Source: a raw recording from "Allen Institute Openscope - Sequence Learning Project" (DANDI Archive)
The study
Head-fixed mice on a running wheel passively watch three 2 s greyscale natural movie clips (A, B, C) while two-photon microscopy images four visual cortical areas at two depths each. It asks whether cortical neurons come to predict a learned sequence, and whether this is common to several areas.

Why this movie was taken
It is one routine excerpt of many, not chosen for its content. Awake male mouse 683238 (101 days, Cux2-CreERT2;Camk2a-tTA;Ai93(TITL-GCaMP6f)), lateromedial visual cortex (LM), 163 µm deep, 64 min into a training session, in the random-order block after 500 A-B-C repeats; one earlier training session on record. GCaMP6f in upper-layer excitatory neurons brightens when a cell fires. Left: fluorescence, fixed contrast. Right: same field as dF/F against each pixel's clip median, 0% (black) to +39% (white), extra smoothing, dim pixels damped; decreases are not shown. Flickering speckle is noise. 142 frames, 0-59.32 s, about 0.42 s apart, each averaging 4 raw frames; 1.2 µm pixels; motion-corrected by the authors. Onsets (s): A 2.8, 4.8, 8.8, 26.8, 42.8, 54.8; B -1.3, 6.8, 10.8, 16.8, 28.8, 32.8, 34.8, 38.8, 52.8; C 0.7, 12.8, 20.8, 22.8, 24.8, 30.8, 46.8, 48.8, 58.8; grey 14.8, 18.8, 36.8, 40.8, 44.8, 50.8, 56.8. Running speed is about 0 throughout.

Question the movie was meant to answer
Which cells, if any, change fluorescence, when, and is there any relation to the clips or grey screen?

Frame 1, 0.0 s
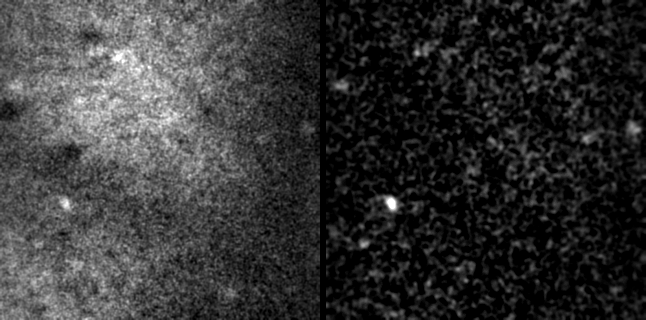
This is layer 2/3 of the lateromedial visual area, where Cux2-positive excitatory neurons carry GCaMP6f. When one of them fires, calcium enters through voltage-gated channels and binds the sensor. In other work the fluorescence rises within tens to hundreds of milliseconds and decays over roughly a second or less after brief firing, so each 0.42 s frame blurs individual spikes. LM receives input from primary visual cortex, along with thalamic and feedback input, and its upper-layer neurons typically fire sparsely and selectively. After 500 A-B-C repeats, random order can separate responses to a clip's content from signals tied to the expected sequence.

At the start, about 1.3 s into clip B, the population is mostly quiet. One compact, soma-sized source in the lower left is bright in raw fluorescence and reaches the top of the dF/F scale, so this neuron has probably just fired a burst. A few weaker patches, near the left and right margins and below the bright cell, may be modestly active cells or processes, but they are close to noise. The diffuse glow is probably neuropil with dim resting somata, and the dark gaps are probably blood vessels. A single frame cannot show whether the active neuron is responding to B or firing spontaneously; later B presentations will test that.

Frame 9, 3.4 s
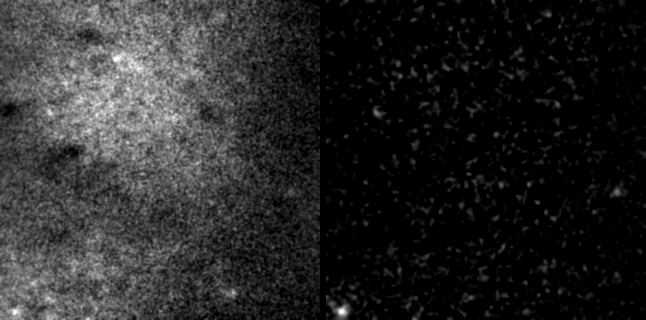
Activity passes between different single neurons, with no shared population response. The first cell's transient decays, still visible but much weaker at 0.4 s and gone by 1.3 s, as expected once firing stops and calcium is cleared. Late in clip B, at 0.4 s, a round soma in the brighter neuropil and a weaker source well below the first cell are active. Both are dark again by 1.3 s.

At 1.3 s, about 0.6 s into C, two other sources light up: a small one just below the first cell and one at the far upper edge. Both are gone at 1.7 s, so these were probably brief spike bursts. The rest of C is quiet. About 0.6 s into A, a neuron at the lower field edge fires strongly, now the only clear transient.

These latencies would allow visual responses, but single occurrences cannot rule out spontaneous firing. The faint, field-wide rise at 2.9 s could be neuropil activity or a small focus or brightness change; it is gone by 3.4 s.

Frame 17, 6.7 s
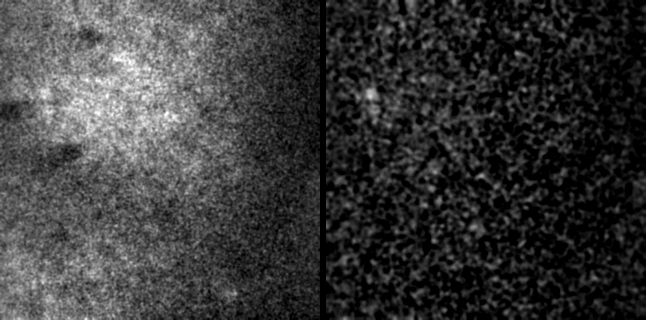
The neuron in the lower-left corner of the field gives the first repeatable hint of stimulus locking. Its calcium has mostly cleared at 3.8 s, then rises strongly again at 5.5 s, about 0.7 s into the second A, after 0.6 s in the first. This neuron is probably driven by some feature of A at that moment. Two matches do not prove it, but A at 8.8 s will test it near 9.3 to 9.5 s. A dim lower-right-margin source also rises weakly about 1.0 s into both A clips (3.8 and 5.9 s), so it may be a second A cell.

Other cells are less consistent. A soma in the brighter upper neuropil fires late in the first A (4.6 s). Late in the second (6.3 s), a weaker source lights up at or just beside it, along with a neuron right of centre that was dark at 4.6 s.

At 6.7 s fluorescence rises by about 4% across the field, and a soma-sized source toward the left margin brightens with it, probably a weakly firing neuron. The frame falls around the A-to-B switch, too early for a response to B's content. The brighter neuropil gains over three times more signal than the dimmest tissue, and vessel contrast stays within its usual range, so neuropil activity fits better than a shift in focal plane.

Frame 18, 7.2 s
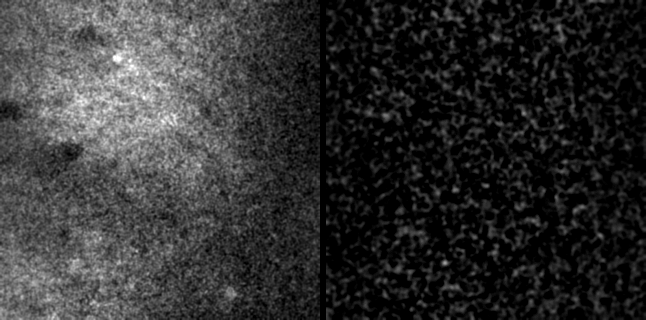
The population falls quiet again about 0.4 s into clip B: no neuron rises clearly above the noise in dF/F. Quiet here does not mean silent, because in transgenic GCaMP6 mice only a minority of one- and two-spike events were detected under typical population-imaging conditions (PMC8060029).

The field-wide rise has shrunk from about 4% to 1.6% within one frame, and the soma-sized source toward the left margin has gone. The vessel gaps keep the same contrast in both frames, so there is no sign that the tissue moved or left focus. A brief bout of neuropil activity with one weakly firing neuron is the simpler reading, so the left source may count as a weak spike response at the A-to-B switch.

A compact bright spot in the upper neuropil, and another low in the field, are bright in raw fluorescence but not in dF/F. They are probably cells or processes with high resting sensor signal that are not firing strongly now.

The silence does not argue against B tuning. The first neuron was active about 1.3 s into the previous B, so its test comes near 8.1 s.

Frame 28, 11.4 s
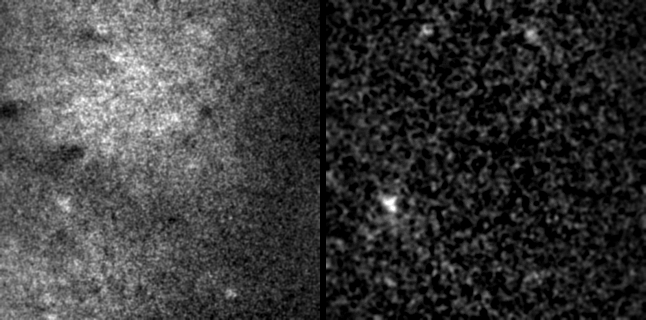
Upper-layer neurons keep firing in small, changing sets, but the A-linked signals return. The first cell's B test fails: nothing rises at its site at 8.0 or 8.4 s, when only a lower left-margin source is clearly active, 1.2 to 1.6 s into B. As B ends (8.8 s), a weak upper left-margin source appears.

About 0.5 s into the third A (9.3 s), the lower-left-corner neuron rises on time again, though less strongly, so its locking to A gains support. A separate neuron near the middle of the lower edge brightens from 8.8 to 9.3 s, and a soma a little above that one fires strongly. At 9.7 to 10.1 s, 0.9 to 1.3 s into A, the lower-right-margin source rises for the third time and a soma in the brighter neuropil fires. The neuron right of centre that fired late in the previous A joins at 10.1 s. Most of this is gone by 10.5 s, suggesting brief firing to late features of A.

At 11.4 s, 0.6 s into B, a left-side neuron fires strongly at the first cell's site, so B tuning is possible again; two weaker sources appear near the upper edge. The 4% field-wide rise adds nearly as many counts to dim tissue as to bright, which fits screen light reaching the detector as well as neuropil input.

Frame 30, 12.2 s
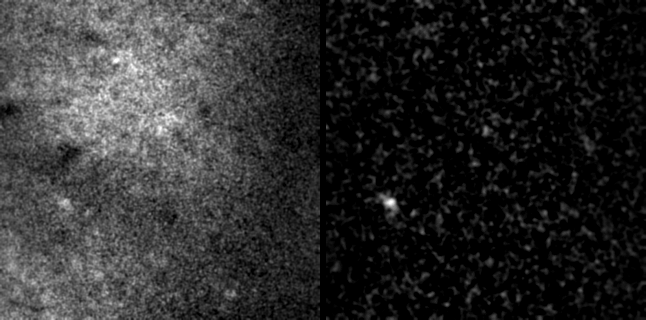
The left-side neuron keeps its calcium high through the middle of B while the rest of the population falls nearly silent. Its soma is brighter at 11.8 s than at 11.4 s, then weaker but still clear at 12.2 s, 1.4 s into the clip. This outlasts several earlier one-frame transients, so the cell probably fired more spikes or kept firing past 11.4 s; sensor decay alone could account for the last frame. It occupies the same site as the cell that was bright 1.3 s into the B at the start, so this is the same neuron active in the middle of B for a second time.

The two upper-edge sources are weaker or gone by 11.8 s, as expected for brief, weak firing. A faint upper left-margin source appears only then, 1.0 s into B. A similarly faint signal was present at that site 1.3 s into the first B, so it may be a second mid-B cell. It is far from the lower left-margin source of the B at 6.8 s, which is silent here.

The left-side neuron did not respond to the B at 6.8 s, so any B drive is unreliable. B at 16.8 s tests it again near 17.4 to 18.2 s.

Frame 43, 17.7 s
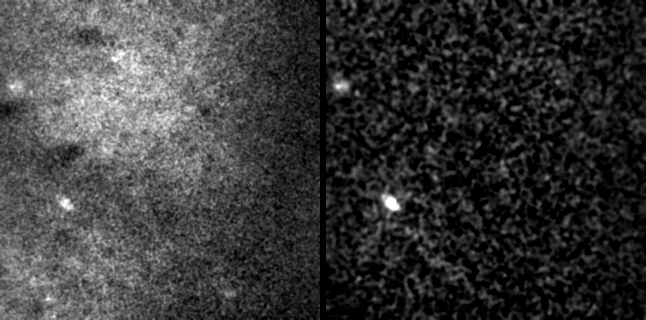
The left-side neuron passes its B test: it is dark at 16.8 s, just as B begins, but fires strongly by 17.7 s, 0.9 s into the clip. It was also active 0.6 to 1.4 s into the preceding B and 1.3 s into the first, so a mid-clip feature probably drives it, though unreliably, since the B at 6.8 s failed. The upper left-margin cell fires with it, as it did more faintly in those same two Bs.

Other neurons fire between these events. As the preceding B ends (12.6 s), a weak upper left-margin source appears just above that cell, as at the end of the B before. A lower-right neuron is strongly active from 13.0 s, 0.2 s into C, and weaker by 13.9 s. It sits at the lower bright spot, so that high resting signal belongs to a cell that can fire. At 13.5 s, 0.7 s into C, a soma beside the large vessel gap saturates dF/F together with a weaker neighbour, both for essentially one frame.

Grey does not silence the area. A lower-edge source lights up at 15.1 s, and a neuron in the brighter neuropil fires strongly from 16.0 s and is still fading at B onset. The latter is probably spontaneous firing or a late offset response.

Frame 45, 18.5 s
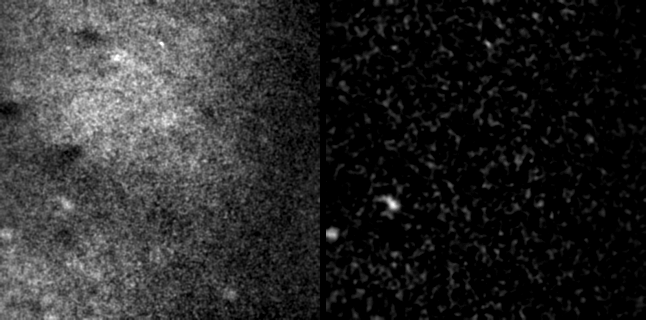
The left-side neuron repeats the course it followed in the previous B: strong calcium for about two frames, then decline. It is still at the top of the scale at 18.1 s, 1.3 s into the clip, and clearly weaker by 18.5 s. This supports a mid-clip B drive, allowing for the coarse sampling, but the failure in the B at 6.8 s still stands. B at 28.8 s tests it near 29.4 to 30.1 s.

A second neuron, at the lower left margin, fires strongly at 18.1 s and is already fading by 18.5 s, so its burst was probably short. It sits at the site that was active 1.2 to 1.6 s into the B at 6.8 s, the very clip in which the left-side neuron stayed silent, so B may recruit different members of a group on different presentations. Beside the left-side neuron, a faint ring appears only at 18.1 s, probably a weakly active soma whose nucleus excludes the sensor. The upper left-margin cell weakens and falls to noise by 18.5 s.

The field-wide signal also drops at 18.5 s, from 3% above baseline to just below it, with vessel contrast unchanged. Less neuropil activity or less screen light late in B could explain this; a focal shift is not supported.

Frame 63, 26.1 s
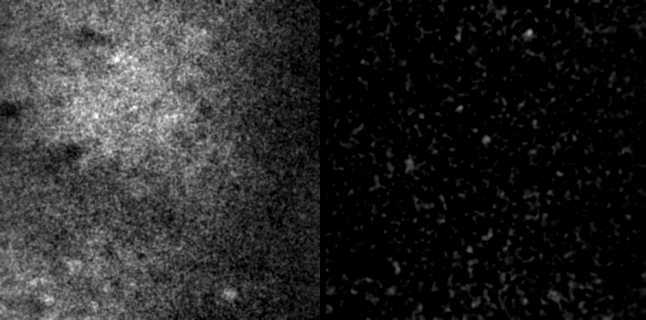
The lower-right neuron fires the strongest burst so far, while the rest of the population stays sparse through three consecutive C clips. It shows no clear response in the first C, saturates the display from 23.6 s, 0.8 s into the second, and is weaker but still elevated at 24.8 s. So much calcium 1.2 s later suggests a large or continued spike train. By 26.1 s, 1.3 s into the third C, its dF/F is near baseline. Because this burst followed C, the end of B is not needed to drive the cell, but C locking is inconsistent. Spontaneous bursting or state-dependent gain could explain the variability.

Just after B gives way to grey (18.9 s), the upper left-margin source seen as the two previous Bs ended fires again, more strongly. The left-side neuron is dark in grey and at the C times, fitting its proposed B preference. A neuron right of centre is weakly active at 23.1 s and clearly at 25.2 to 25.7 s, 0.4 to 0.9 s into the third C. A smaller neuron left of the bursting cell lights up at 24.8 s and is gone by 26.1 s.

The faint field-wide rise at 21.0 to 21.5 s, early in C, returns at 23.1 s early in the next. It is equally large in dim and bright tissue, so screen light may contribute as much as neuropil.

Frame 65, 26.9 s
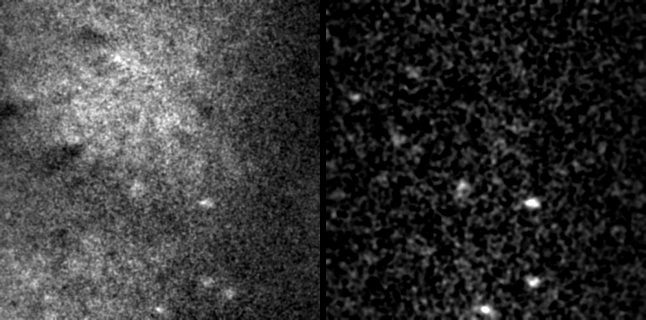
Several neurons become active together as A replaces the third C, after near silence at 26.1 and 26.5 s. At 26.9 s strong calcium signals appear in a neuron right of centre, one at the lower edge, and one just beside the lower-right burster, with a weaker soma nearer the middle. The burster keeps its resting glow without a clear dF/F rise, so its neighbour is a separate cell.

The nominal latency is only about 0.1 s, though frame averaging blurs it. Fast visual input at A onset or firing to the end of C could explain this. The right-of-centre neuron is the one already active during the third C at 25.2 to 25.7 s, not the one that fired late in earlier A clips, so the end of C may suit it better. The lower-edge neuron was active 0.0 to 0.5 s into the previous A, so an early-A drive is plausible. The lower-left-corner neuron is still dark, as expected if it waits until about 0.5 s.

The field also brightens by about 3%, as it did near two earlier A onsets (2.9 and 8.8 s), while vessel contrast and image alignment stay steady. Screen light or neuropil input therefore fits better than a focus shift, and the compact cell signals stand out above it.

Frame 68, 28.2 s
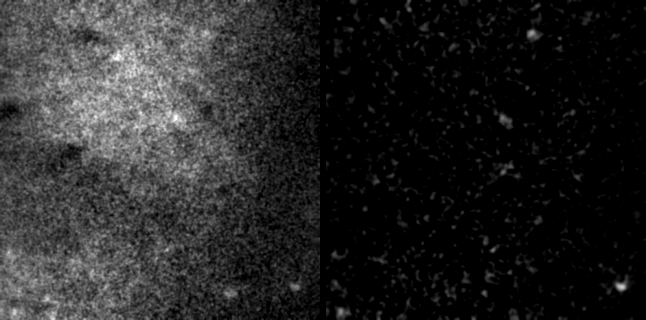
Activity hands over from the onset group to other single neurons as A plays, and several keep their earlier A timing. Of the cells bright at 26.9 s, the lower-edge neuron shows a graded, calcium-like decline, still elevated at 27.3 s and gone by 27.8 s. It was also active in the first half second of the previous A, so an early-A drive is likely. The right-of-centre cell, the burster's neighbour and the mid-field soma vanish within one frame, consistent with brief firing and fast GCaMP6f decay.

In the brighter neuropil, one neuron fires at 27.3 s. A separate one just below it fires at 27.8 s, 1.0 s into A, and fades by 28.2 s; it sits where a soma fired 0.9 to 1.3 s into the previous A. The lower-right-margin neuron starts at 27.8 s and strengthens by 28.2 s. Weaker rises at its site came about 1 s into each earlier A, so this is its fourth match. The lower-left-corner neuron rises weakly at 27.3 and 28.2 s, and an upper-right soma is faintly active at 28.2 s.

The right-of-centre neuron that accompanied the late-A soma at 10.1 s stays dark, so that partner is unreliable, whereas the late-A soma itself repeats.

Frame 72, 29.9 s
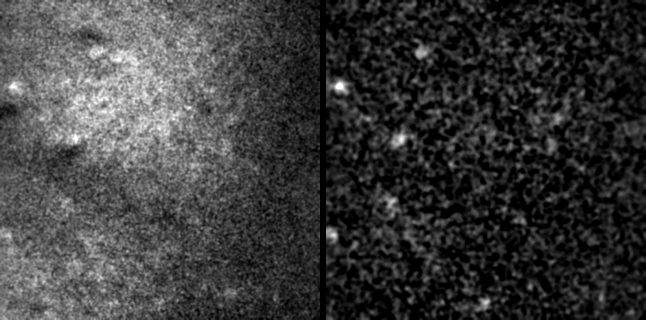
B now recruits several neurons together, about 1.1 s after it starts, the strongest sign so far of stimulus-linked activity. The late-A cells are all dark by 28.6 s, and the population stays quiet through B onset at 29.0 s. At 29.9 s the upper left-margin cell, the lower left-margin cell and an upper-neuropil soma are all active, and the left-side neuron appears as a weak ring at its usual site. The two margin cells and the left-side neuron fired in the previous B as well, so a mid-clip feature probably drives a small group whose members vary in strength from one presentation to the next. The left-side neuron is weaker here than 0.9 to 1.0 s into the two previous Bs.

A soma beside the large vessel gap, faint at 29.4 s and stronger at 29.9 s, is a different cell well above the left-side neuron and has no earlier B record. Weaker sources include one at the lower edge.

The field-wide rise starts at 29.4 s, 0.6 s into B as at 11.4 s, and reaches 4 to 5% at 29.9 s. The vessel gaps keep their contrast and the lower-right resting spot shows no measurable dimming. Brighter neuropil gains more than dim tissue at 29.9 s, so shared neuropil input is likely, with screen light a probable addition.

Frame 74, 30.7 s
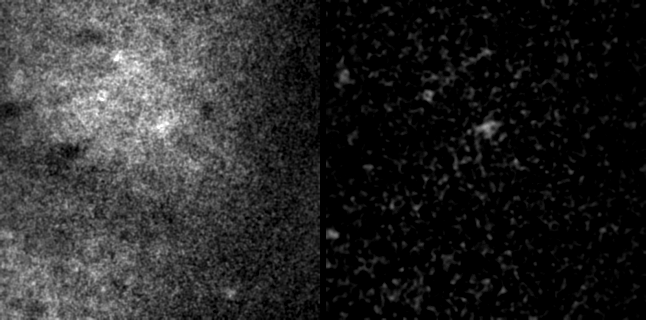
The B-linked activity moves to partly different neurons as the clip ends, and two cells repeat their earlier timing. The lower left-margin neuron, only moderately active at 29.9 s, saturates dF/F at 30.3 s, 1.5 s into B, and is mostly faded by 30.7 s. At the same site it fired strongly 1.3 s into the previous B and was fading by 1.7 s, so a late-middle feature of B probably drives it. The left-side neuron strengthens from a ring to a clear soma at 30.3 s and is near noise by 30.7 s, passing its test with a later and weaker response.

The upper left-margin cell falls to a faint trace and the vessel-side soma is lost within one frame. One soma in the brighter neuropil fires at 30.3 s and leaves a faint ring at 30.7 s, consistent with calcium decay around a sensor-free nucleus. A small neuron in the lower field also fires at 30.3 s. At 30.7 s, 1.9 s into B, a weak source just above the upper left-margin cell appears, as it did near the end of the three previous Bs.

The field-wide signal falls from nearly 3% above baseline to just below it as B ends. The same fall ended the two previous Bs, so it probably follows the clip rather than focus recovery.

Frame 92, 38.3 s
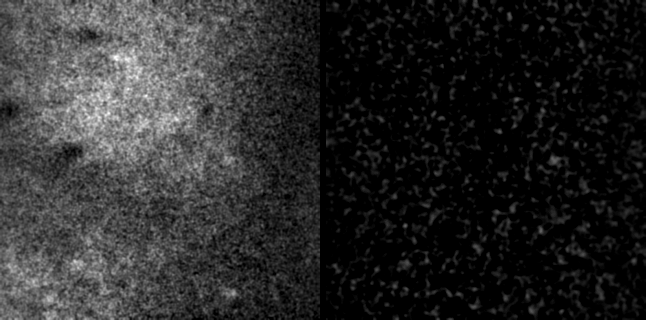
The same two left-side neurons fire strongly in the middle of both of two consecutive B clips, which makes a B drive convincing. In the first, the upper left-margin cell and the soma below the large vessel gap, the neuron first seen at the start, are bright at 33.7 and 34.1 s, 0.9 to 1.3 s into B. An upper-neuropil soma and a dim right-margin source join at 34.1 s. In the second, both left-side cells saturate dF/F at 35.8 s, 1.0 s into B, and decline by 36.6 s. The lower left-margin neuron is weak in the first and absent in the second, so it is less reliable.

The population is quiet 0.4 s into the first B, as in earlier Bs. A milder field-wide rise accompanies both responses while the vessel gaps keep their contrast. At 34.9 s, just as the first B ends, the source above the upper left-margin cell fires strongly, again at about 2 s.

Not all firing follows B: the neuropil soma left as a faint ring at 30.7 s brightens again 0.8 to 1.2 s into C, and an upper-right neuron fires at 32.8 s as C ends. By grey at 37.0 s the B responders are dark, and activity is near noise at 38.3 s. B at 38.8 s tests both left-side cells near 39.8 s.

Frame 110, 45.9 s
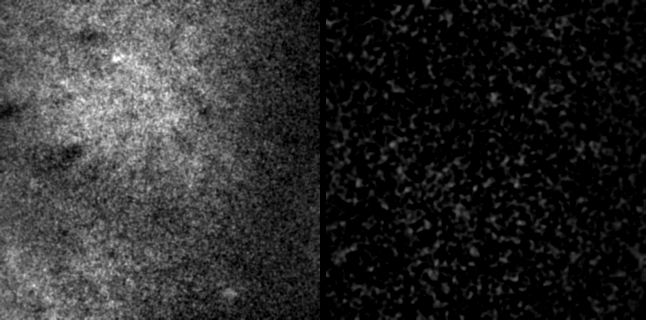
Both B and A again recruit small groups of neurons, while grey keeps the population sparse but not silent. At 38.7 s, 1.9 s into grey, an upper-left neuron fires moderately, just before B. At 39.5 s, 0.7 s into B, the upper left-margin cell starts and is bright at 40.0 s, repeating its mid-B response. The lower left-margin neuron saturates dF/F at 40.0 to 40.4 s, 1.2 to 1.6 s into B, near its earlier timing. The left-side neuron below the large vessel gap fails, its second miss in eight Bs. Another lower-left neuron, without a B record, fires at 39.5 s. All are dark by 40.8 s.

At 42.9 to 43.3 s, 0.1 to 0.5 s into A, the lower-edge neuron and mid-field soma fire as they did in the previous A, and the lower-left-corner cell follows at 43.3 s. At 43.8 s, 1.0 s into A, the late-A soma in the brighter neuropil and the lower-right-margin neuron are active on time, both dark at 44.6 s. A therefore recruits an early and then a later group.

In grey, a mid-right neuron fires at 41.2 s. The soma above the large vessel gap and a lower-left-margin neuron are weakly active at 45.0 to 45.4 s, and nothing clear remains at 45.9 s. The field-wide rise returns mid-B with vessel contrast intact.

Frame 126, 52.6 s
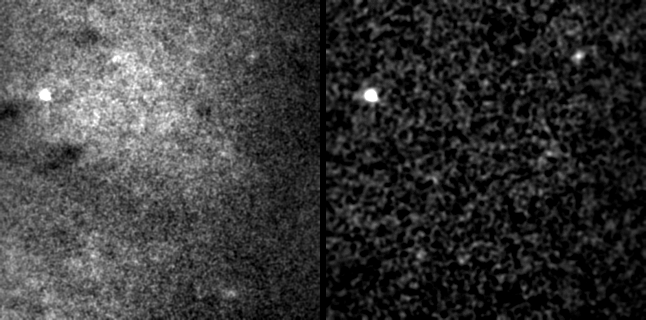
Grey periods now bring firing that repeats its timing. An upper-left neuron saturates dF/F at 46.3 to 46.7 s, 1.5 to 1.9 s into grey, leaving a weak tail at 47.1 s, 0.3 s into C. It does so again at 52.2 to 52.6 s, 1.4 to 1.8 s into the next grey, before B. It also fired 1.9 s into the grey at 36.8 s. A delayed offset response, or firing timed to the end of the fixed 2 s interval, would explain this; a drive by the next clip would not, because firing starts first and C and B both follow. It is a separate cell from the upper left-margin B neuron, whose selectivity is unaffected.

The two C clips engage different neurons. One soma above the large vessel gap fires 0.7 to 1.2 s into the first and is dark by 49.2 s; its neighbour fires strongly 0.8 to 1.3 s into the second. Around the C-to-grey switch (50.9 s), a neuron beside the lower-right burster saturates dF/F, with an upper ring-like soma and the vessel-side soma active. An upper-right neuron follows at 51.3 s, and a lower-left-margin neuron fires 0.9 s into grey. Another upper-right cell is active at 52.6 s.

The field-wide signal also rises late in grey, more in bright tissue than dim, so spontaneous neuropil activity adds to any screen-linked change.

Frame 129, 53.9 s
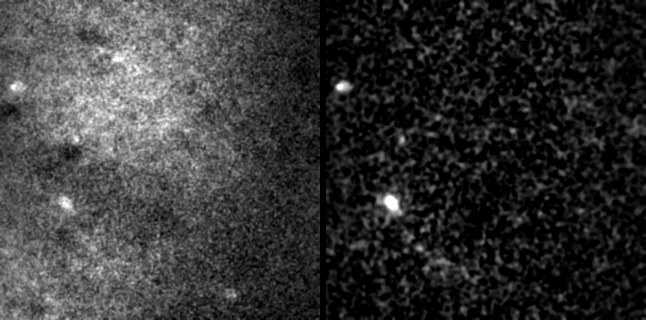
Mid-B activity returns in the same two left-side neurons. The upper left-margin cell is barely detectable 0.6 s into B (53.4 s) and bright at 1.1 s (53.9 s). Over the same two frames, the soma below the large vessel gap goes from a faint ring to saturating dF/F. Both occupy the sites that fired together 0.9 to 1.3 s into B at 33.7 and 1.0 s into B at 35.8 s, so a mid-clip feature probably drives both, though unreliably, since each has missed at least one B. A weak source beside the vessel gap also appears. The lower left-margin B neuron stays dark this time.

The upper-left neuron active before B stays saturated at 53.0 s, fades at 53.4 s and is gone by 53.9 s, so it probably fired a longer burst around the grey-to-B switch. Because it and the margin cell are visible separately at 53.4 s, they are different neurons. The upper-right cell is dark by 53.0 s.

The field-wide signal dips to about 1% above baseline at 53.0 s, then holds near 2.6% at 53.4 and 53.9 s, as in the middle of earlier Bs. The cell responses stand well above this background, so the broad rise alone cannot produce them, but they do not occur without it.

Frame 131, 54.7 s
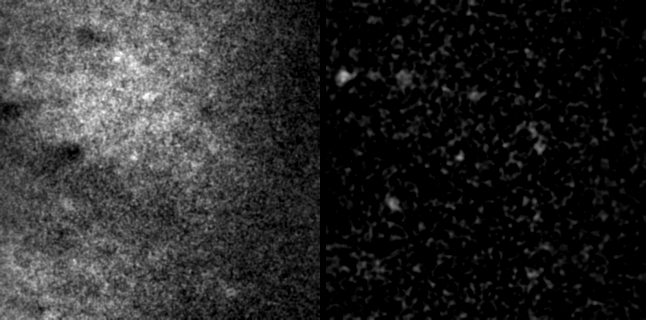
The two mid-B neurons switch off on different schedules as the clip ends. The soma below the large vessel gap stays near the top of the dF/F scale at 54.3 s, 1.5 s into B, then falls to a weak remnant by 54.7 s, nominally just before A. Two bright frames followed by decline repeat this cell's course in the B at 16.8 s, probably a longer burst to a mid-clip feature. The upper left-margin cell is already faint at 54.3 s, suggesting briefer firing.

The moderate source near the margin at 54.7 s lies about one soma higher and is a separate neuron. It sits well away from the upper-left cell that fired before B, at the site active 1.8 to 2.1 s after the onset of five earlier Bs (8.8, 12.6, 18.9, 30.7 and 34.9 s). With this sixth match in nine Bs, the neuron is probably driven by the last part of B or by its end, whichever stimulus follows. Together with the mid-B cells, it suggests that different neurons mark successive parts of the clip.

Weak sources also appear in the upper neuropil. The field-wide signal drops from about 2% above baseline to 1% below, as it did at the end of earlier Bs, making these faint sources easier to see.

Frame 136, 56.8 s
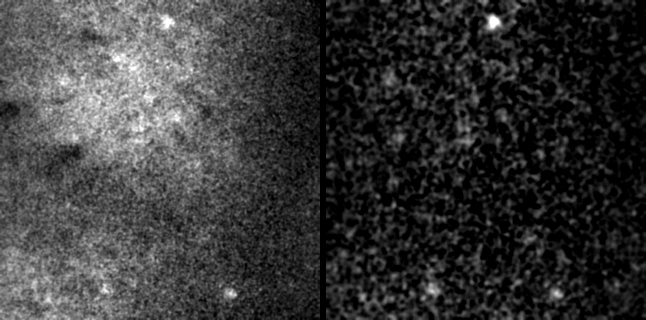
A recruits neurons in succession, with several repeating their earlier A timing. At 55.1 s, 0.3 s into the clip, the lower-edge neuron and the mid-field soma fire briefly, each matching its early response in the two previous A clips. A soma just above the large vessel gap saturates dF/F with them, stays bright at 55.5 s, then declines to a faint remnant by 56.4 s, as expected for calcium clearance after a longer burst. A cell at that site fired during C, so it is probably not A-selective.

At 56.0 s, 1.2 s into A, the late-A soma in the brighter neuropil and the lower-right-margin neuron fire, both fading by 56.4 s. The margin neuron has now risen about 1 s into all six A clips, and the soma clearly in four. The lower-left-corner neuron also rises, more weakly and later than usual, completing six of six. Different neurons therefore mark early and late parts of A.

An upper-edge neuron fires from 55.5 s, weakens, then is bright again at 56.8 s, the nominal grey onset, when the lower-right burster is modestly raised. The field-wide rise then is three times larger in bright tissue than in dim, so neuropil input is likely, and renewed firing of the upper-edge neuron remains possible.

